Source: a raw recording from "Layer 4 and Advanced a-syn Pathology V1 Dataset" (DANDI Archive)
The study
Alpha-synuclein preformed fibrils, which seed Lewy-like aggregates, were injected into mouse primary visual cortex (V1), and neuronal calcium was imaged there in vivo months later, in layer 4 (other mice) and at an advanced stage (Thy1-jRGECO1a mice, 11-13 months).

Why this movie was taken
It is one of many runs collected to follow V1 activity, here a spontaneous run in live mouse 1166, 12 months after injection. The file does not say whether this mouse received fibrils or was a control. Two-photon imaging of jRGECO1a, a red calcium indicator in excitatory neurons that brightens when they fire; it does not label aggregates. Left: fluorescence, fixed contrast. Right: the same field as dF/F against each pixel's 30th percentile in this clip, black 0% to white +28%; fine speckle is noise, embossed edges are tissue motion. The clip covers 59.6 s (150 frames, 0.4 s apart, each averaging 4 raw frames), cut from raw frames 2191-2790 of 3000. Frames were rigidly aligned (shifts up to 1 px) and smoothed in time and space; bleaching was not corrected. Brief events are blurred. Scale and cortical depth are not given; the picture may be rotated or mirrored. It was not chosen for its content and may be uneventful.

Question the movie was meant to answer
Does fluorescence change during spontaneous activity in this field, and if so where, when and how synchronously?

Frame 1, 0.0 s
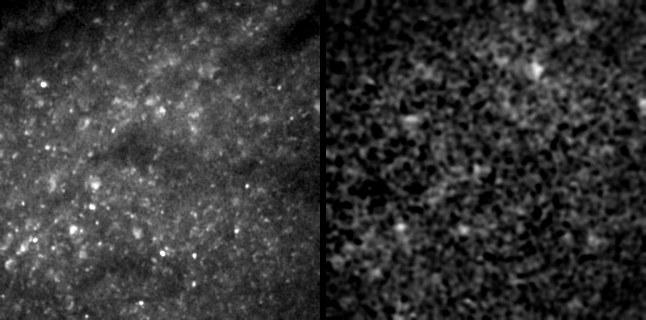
Excitatory neurons in the visual cortex of a living mouse are being watched at rest, with no stimulus imposed. When such a neuron fires, voltage-gated channels admit calcium, which binds jRGECO1a and brightens it; pumps and buffers then clear the calcium over hundreds of milliseconds, so a burst outlasts its spikes. The soft haze is probably neuropil, the mesh of dendrites and axons, with rounded cell bodies scattered through it and dark bands that are probably vessels or their shadows. The sharpest puncta may be cut processes or indicator held in lysosomes, which jRGECO1a is known to enter; they cannot be read as alpha-synuclein aggregates, which are unlabelled. In other work, seeded aggregates disturb synapses and excitability, but this mouse's treatment is unknown.

At this moment activity looks sparse. Only a few compact sites stand above their own baseline, and several coincide with soma-like profiles, including two in the lower part of the close-up, suggesting a few cells with raised calcium while most neighbours and the neuropil stay near baseline. The flattened patch at the upper edge of another cell could instead be slight tissue movement. One frame cannot show whether these signals are rising or decaying, or whether the cells fire together.

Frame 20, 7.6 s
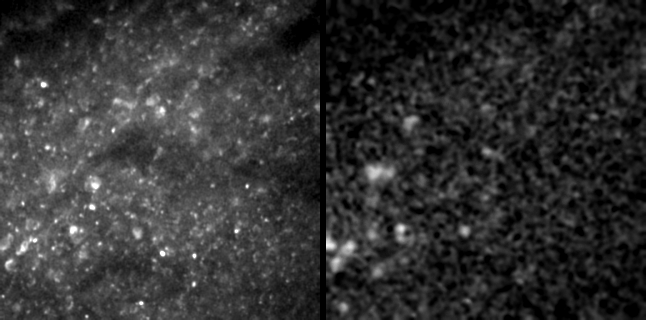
The excitatory neurons alternate between brief shared rises in activity and separate firing by individual cells. The first rise is regional: at 1.6 to 2.0 s several members of the lower-left cell cluster fire together and the neuropil around them climbs about 8%, while the opposite upper part stays near or below baseline until 2.0 s. By 3.2 to 4.0 s the neuropil is raised across the field with several separated somata, and at 5.6 s it rises again, by about 7%. Shared synaptic drive could produce this. The bright, stable puncta do not follow these rises, which argues against a focus or brightness shift.

The cells then part ways. The soma just below the central dark band stays bright from 2.8 to 6.8 s, with a dip near 4.8 s, while another above that band is bright only from about 3 to 4.4 s. Since calcium from one short burst should clear sooner, the first cell probably fired repeatedly. It is back near baseline by 7.6 s, when a neighbouring pair of sites and the lower-left cell cluster are active instead, with the neuropil only modestly raised.

The flattened patch seen at the start later becomes compact and recurs at the same cell, so calcium is now likelier.

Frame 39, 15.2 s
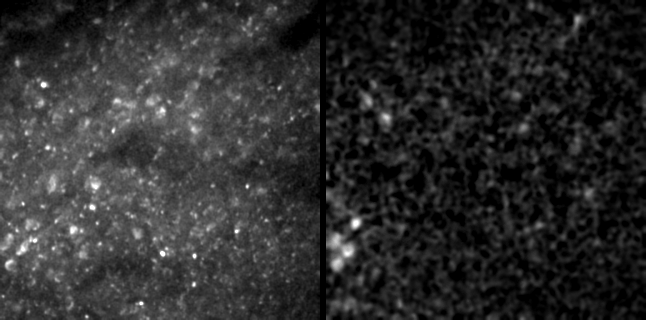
The excitatory neurons now fire in shifting local groups rather than as one field-wide population. By 8.8 s scattered sites rise with the neuropil, most clearly above the central dark band, though streaked edges hint that slight tissue movement adds to some of them. The soma just below that band is bright again from 8.8 to 10.0 s, so this cell fires in repeated episodes separated by quiet.

Activity then persists above the band, where one soma builds steadily from 10.0 s to a peak near 11.6 s even though the neuropil falls below baseline at 10.4 s and only later recovers. That cell is therefore not simply following the shared drive. The lower-left cluster is nearly silent until about 11.6 s, then the pattern reverses: by 12.8 s several of its members brighten strongly together, fewer remain bright at 14.0 s, and several are up again at 15.2 s. A nearby soma outside the cluster is active from about 10.8 to 14.8 s, then falls, and the soma below the band is briefly active again near 13.6 s.

Shared local input probably groups the cluster cells, but their unequal timing suggests each also follows its own inputs and excitability.

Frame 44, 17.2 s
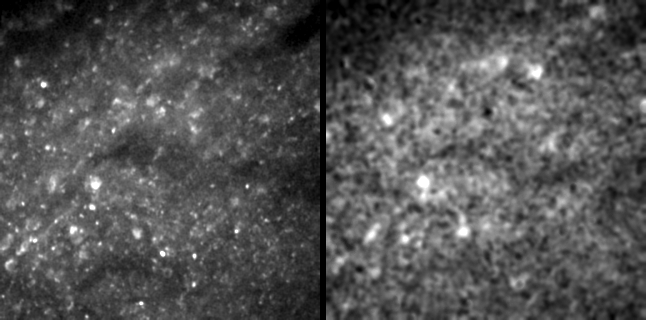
The excitatory neurons pass from local firing through a field-wide lull into the strongest shared activation so far. The lower-left cluster winds down unevenly: most members fade from 15.6 s, while one reaches its own peak at 15.6 s and decays through 16.4 s, as expected if its firing stopped later and calcium was then cleared. By 16.4 s somata and neuropil alike are mostly near or below baseline.

The neuropil then rises broadly at 16.8 s and to about 11% above baseline at 17.2 s, when separated somata stand out, including the repeatedly active one below the central dark band. Below it, another soma brightens with a thin extension, possibly its proximal dendrite. The lower-left cluster takes little part, so different cells are recruited.

This quiet-to-active switch resembles the network-wide synaptic drive of cortical up states. In anaesthetised Thy1-GCaMP6f mice neuropil calcium does track the local field potential [PMC9950142], but calcium alone cannot establish the state here. A brightness or focus shift is unlikely to explain the rise: the stable puncta change by under 2%, and the large vessel-like band at the field's upper edge hardly rises.

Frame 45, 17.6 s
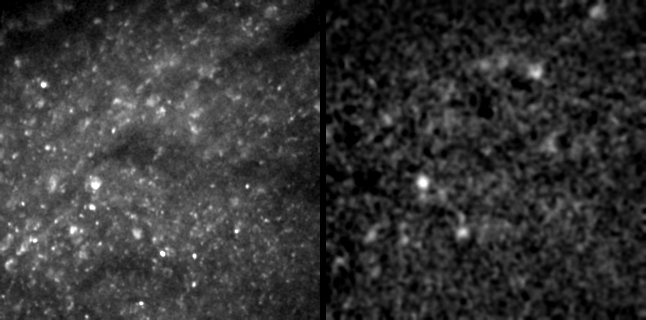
The shared activation ends almost at once, leaving calcium raised in only a few neurons. Within 0.4 s the neuropil falls from about 11% to 4% above baseline, while the repeatedly active soma below the central dark band stays bright. The soma beneath it and two toward the upper right dim mainly because the surrounding haze falls; at least the lower soma and one upper-right soma stand about as far above their surroundings as before. The thin extension keeps its shape and its link to the lower soma, strengthening the reading that it is a proximal dendrite.

Small dendrites and axons generally clear calcium faster than somata, so loss of common synaptic drive could produce this order; the persistent cells may also have fired more or later. The speed fits calcium clearance: half-decay times of 110 to 180 ms were measured in visual cortex neurons of Thy1-jRGECO1a mice [PMC6181368], so one 0.4 s step is long enough for a brief population burst to end. The stable puncta keep their brightness through the drop, which a focus or brightness shift would not allow. A compact site left of the central field fades quickly too, as a cell that fired only with the burst would.

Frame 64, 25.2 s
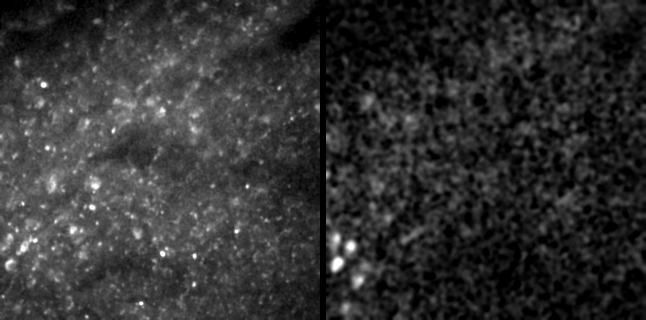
The lower-left cluster of excitatory neurons now behaves as a local group, firing largely independently of the field-wide rhythm. The repeatedly active soma below the central dark band decays gradually through 19.6 s, two somata above the band fire around 18.4 s, and by 18.8 s several cluster cells begin to brighten. By 20.0 s the neuropil is near baseline, yet one of them is strongly bright.

The neuropil then rises broadly at 21.2 to 21.6 s, recruiting the repeatedly active soma again, a neighbour and several distant cells, but only part of the cluster. A different cluster cell fires around 22.8 s. At 24.0 s the neuropil sinks to a deep low while several cluster cells stay raised, and by 25.2 s at least four are bright, including the one active at 20.0 s, which had dimmed in between.

A shared local input, or connections among these cells, probably drives them, with membership changing each time. Their rotation and their brightness during field lows do not fit a focus shift. The stable puncta also keep their brightness as the field rises and falls, so the shared swings are mainly calcium or other diffuse signal rather than optics.

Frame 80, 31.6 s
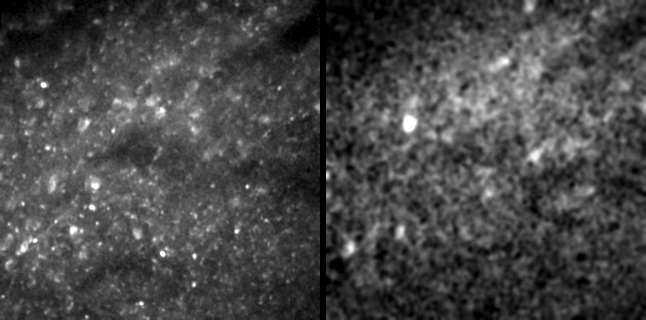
The excitatory neurons move from local firing through a field-wide rise and a low, then into another shared rise. The lower-left cluster falls nearly silent by 27.2 s while several modest, soma-sized sites appear above the central dark band. At 27.6 to 28.0 s the neuropil is broadly raised and many separated somata are active together, including the repeatedly active one below the band. By 28.4 s one cluster cell, bright at 25.2 s, is strongly active again. It dims as the neuropil sinks at 29.6 s, then brightens with a neighbour at 30.4 s while the field is still low. Such repeated episodes in one cell fit bursts driven by local input, with calcium cleared between them.

By 31.6 s the neuropil is broadly raised, most strongly above the band, and a soma beside the band's upper left edge, moderately raised at 27.2 to 28.4 s, becomes the brightest cell. The cluster mostly drops out, leaving its second cell dimmer. Common drive therefore probably recruits particular neurons rather than all. Elongated, slanted signals right of centre may be processes or slight tissue movement. The stable puncta barely change as the neuropil climbs, so a focus shift is unlikely to have made the swing.

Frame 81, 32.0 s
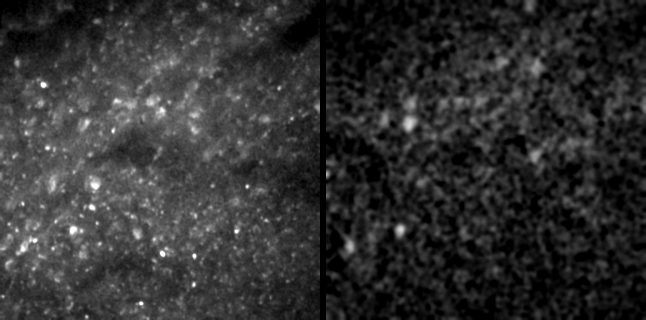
The shared activation collapses fast, as at 17.6 s, leaving calcium raised in only a few excitatory neurons. The neuropil falls from about 8% to 3% above baseline within 0.4 s, and the soma beside the band's upper left edge dims sharply but remains among the brightest cells, as expected if its firing has slowed or stopped and calcium is being cleared. The slanted signal right of centre shrinks to a compact spot, so part of it was probably surrounding neuropil or a process around one active site. A few soma-like profiles above the band stay faintly raised.

The soma just outside the lower-left cluster does the opposite: it holds its signal while the field falls and a cluster cell fades. Loss of common drive alone would not produce that, so it is probably still being driven locally.

The drop is within what this indicator can follow, since half-decay is only 110 to 180 ms in Thy1-jRGECO1a mice [PMC6181368], and the stable puncta again keep their brightness. Both points favour a real end to shared activity over a focus or brightness shift; the unequal responses of individual cells say the same.

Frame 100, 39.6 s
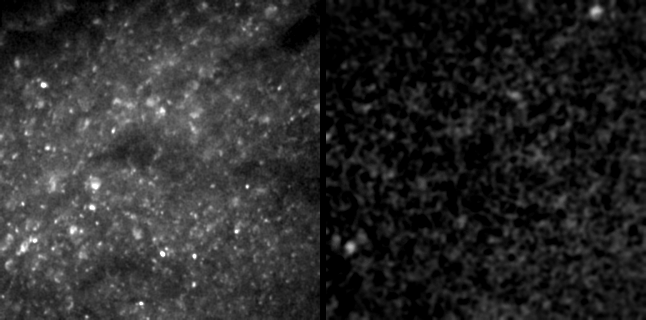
The excitatory neurons keep firing in small, changing sets while the shared signal swings beneath them. In the lower-left cluster, a cell at its outer edge is bright at 33.2 s and still raised at 34.4 s, after the cluster cell and the soma just outside it, both active at 32.0 s, have faded. By then two or three separate somata are active above the central dark band.

Nearly everything sinks at 36.0 s. The neuropil partly recovers at 37.2 s, when the soma beside the band's upper left edge fires again with another toward the upper right, weakly active earlier. Their repeated recruitment suggests that shared drive favours particular cells.

The field is low again at 38.4 s, yet the repeatedly active soma below the band, which joined near 37.6 s, still stands out, so its firing outlasts the shared drive. A further broad rise follows at 39.2 s, with a far upper-right soma at its peak; that soma is still bright at 39.6 s, as is the cluster cell from 32.0 s, with weaker neighbours.

The swings are uneven, with the left side darkest at 33.2 and 36.0 s. Together with puncta that hold their brightness, this argues against a uniform brightness change and favours regional neuropil activity, though a slight tilt remains possible.

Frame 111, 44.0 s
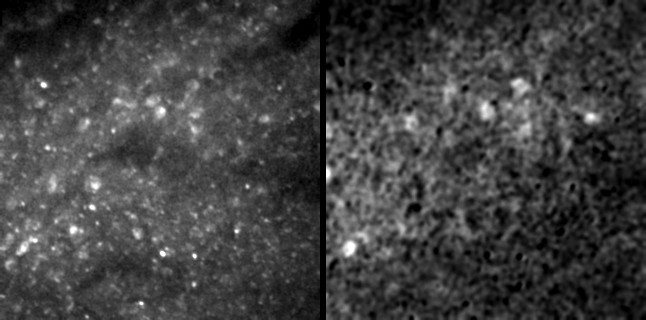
The excitatory neurons fall into a deep field-wide lull, then return to shared activity, with one lower-left cluster cell leading. The distant soma and the cluster cell bright at 39.6 s are both near baseline by 40.4 s, and at 41.6 s almost no cell stands out. At 42.4 s, probably the same cluster cell brightens again while the neuropil is still low, then grows stronger as the neuropil and several somata above the central dark band rise from 43.2 to 44.0 s. A soma farther right is also clearly bright by 44.0 s. The cell's early start suggests local input or greater excitability; one lead does not show that it drives the others.

The shared rise builds over more than a second, as accumulating synaptic drive could produce. However, several stable puncta dim or stay at baseline as the surrounding signal climbs. That argues against a uniform brightness change, but dimming puncta could mean a focus shift that inflates the neuropil rise.

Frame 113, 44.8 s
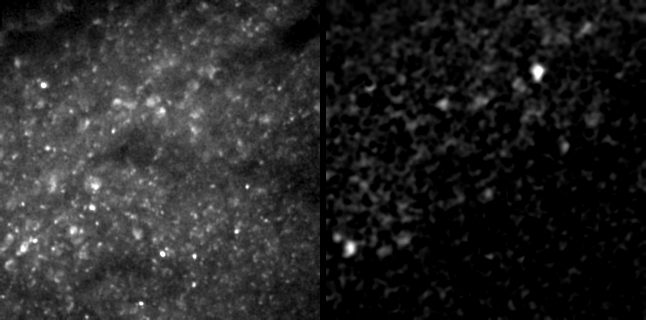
The shared activation ends while one excitatory neuron joins late and one lower-left cluster cell stays active. At 44.4 s, with the neuropil still raised on the left but already falling toward the lower right, a soma toward the upper right that was nearly quiet at 44.0 s becomes strongly bright. It grows further by 44.8 s, when most of the field has dropped near or below baseline. Its abrupt onset and persistence fit a late burst of spikes, perhaps as its inputs arrived later or its threshold was reached later.

The cluster cell that led the rise dims only slightly by 44.8 s, while weaker neighbours stand out as the haze falls, so local drive probably outlasts the shared drive there.

The brightest soma above the central dark band largely fades between 44.0 and 44.8 s. Thy1-jRGECO1a is fast enough for such a fall, but this event is less secure than the earlier collapses: the stable puncta are still dim and slightly blurred at 44.4 s and sharpen again by 44.8 s. The tissue probably moved briefly, in focus or sideways, so part of the diffuse rise and fall may be optical. The late soma gains signal while the puncta sharpen, but by far more than they do.

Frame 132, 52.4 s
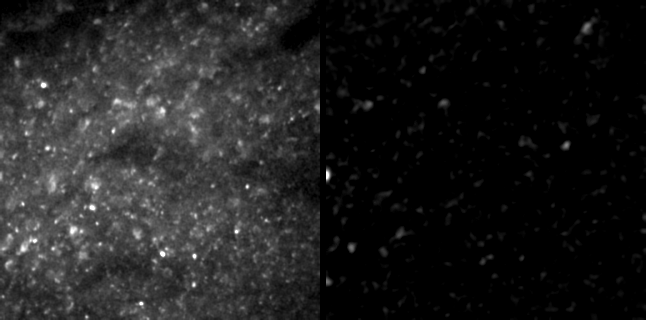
The excitatory neurons pass from local firing through a weak, poorly structured shared rise into a deep lull, then a brief partial recovery. By 46.0 s the late-joining soma has faded to a trace, as expected after a burst ends. In the lower-left cluster, the leading cell dims while neighbours take over, again showing rotating membership. Neuropil and soma-sized profiles above the cluster rise too, most strongly near 45.6 s while the upper right stays near baseline, so this input is probably regional.

At 47.2 s neuropil is only about 2% above baseline but raised nearly everywhere, and few somata stand out: synaptic drive may be mostly subthreshold. The stable puncta do not change with it, so a focus shift is unlikely. Almost every cell is quiet at 48.8 and 50.0 s. Neuropil rises modestly at 50.8 to 51.2 s with one or two somata above the central dark band, then falls by 52.4 s.

A few compact sites then remain, including probably the former leading cluster cell, weakly active again. The brightest lies at the imaging border, where slight movement could produce it, so I would not count it as firing.

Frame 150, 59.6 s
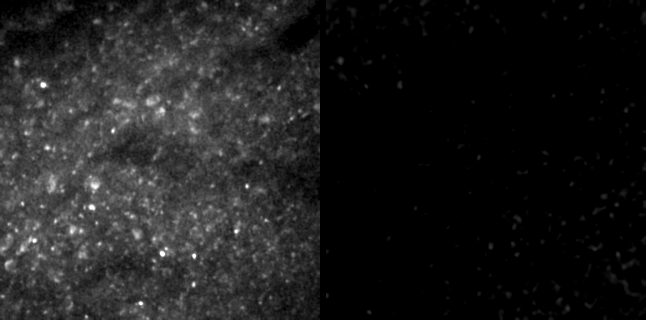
The excitatory neurons pass from a quiet spell into a last shared activation, then drop into a deep field-wide low. A small rise at 52.8 to 53.2 s, strongest on the cluster's side, leaves two lower-left cluster cells modestly active over quiet neuropil at 53.6 s, and by 54.8 s both are near baseline. At 56.0 s the lower of the two is up again, with the neuropil highest on its side. It peaks at 56.8 to 57.2 s, as the soma below the central dark band, probably the repeatedly active one, joins, and the neuropil rise spreads to most of the field by 57.6 s.

By 58.4 s the first cell has dimmed, while a neighbour only weakly raised at 57.2 s becomes the brightest. This handover fits shared regional drive reaching cells with different inputs or excitability.

At 59.6 s nearly all are at or below baseline. Stopped firing and calcium clearance could explain the fall within 1.2 s, and the stable puncta, measured above the haze around them, hardly change, so a focus shift is not needed. The field also fades by about 5% over the minute, probably through bleaching, which makes late lows look deeper. Across the clip, synchrony is partial: particular cells rotate within shared swings.

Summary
Excitatory neurons in this resting visual cortex fire in small, changing sets on top of shared swings in diffuse signal, probably neuropil. Spikes admit calcium, which brightens jRGECO1a until pumps and buffers clear it.

The soma below the central dark band is bright at 2.8-6.8 s, 8.8-10.0 s, 17.2-18.8 s, 21.6 s and 27.6-28.8 s. The lower-left cluster is strongly active at 1.6-2.0 s, 12.8-15.2 s and 24.0-25.2 s. One cluster position is bright at both 31.6 and 44.0 s, so probably the same cell is re-recruited. The soma beside the band's upper left edge peaks at 31.6 s and returns at 37.2 s.

The diffuse signal rises irregularly, about every 1.2 to 3.2 s. The largest rises are at 17.2 s (11%), 31.6 s (8%), 21.2 s, 44.0 s and 5.6 s (each about 7%); some, as at 1.6 s and 45.6 s, stay regional. Shared synaptic drive probably sets the swings, while local input and excitability select the cells. The abrupt drops at 17.6 and 32.0 s are within the indicator's speed, with half-decay of 110-180 ms in Thy1-jRGECO1a mice [PMC6181368].

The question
Mostly answered. Fluorescence does change during spontaneous activity. Compact, soma-sized rises recur mainly in the lower-left cluster, around the central dark band and toward the upper right.

Synchrony is partial. At 17.2, 28.0 and 44.0 s several separated somata rise with the neuropil, whereas at 20.0, 24.0 and 30.4 s cluster cells are bright while the field is low. Members also alternate, as at 57.2-58.4 s.

The field-wide swings are mostly not optical: the stable puncta keep their brightness, above the surrounding haze, through nearly all of them, including the fall at 59.6 s. The exception is 43.6-44.8 s, when puncta dim by up to 8% and blur, so movement contaminates that rise and fall. A fade of about 5% over the minute, probably bleaching, deepens the late lows. Frames 0.4 s apart cannot resolve spike order, and one mouse of unknown treatment says nothing about alpha-synuclein.

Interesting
1. Lower-left cluster cells fire together during field lows, with changing membership. After local haze is subtracted, their pairwise correlation averages 0.21, against 0.07 among other active cells, though overlap of close neighbours may add to it. They may share local input or connections. Confidence is moderate that this is neural, low on mechanism. Test over the full run, then stimulate single cells optically and look for followers.

2. Cells join shared rises at different times: a cluster cell leads from about 42 s, while an upper-right soma joins at 44.4 s and outlasts the collapse at 44.8 s. Input timing or excitability may differ. Confidence is moderate for the timing, low for any fixed order, because movement overlaps this event. Test whether the order repeats across many events using faster imaging.

3. The shared swings resemble cortical up and down states or arousal changes. Neuropil calcium tracks the local field potential under anaesthesia in Thy1-GCaMP6f mice [PMC9950142]. Confidence is moderate that the swings are neuropil calcium, low on the brain state, which is not recorded. Test with simultaneous field potential, pupil and running records, plus a calcium-insensitive fluorophore.

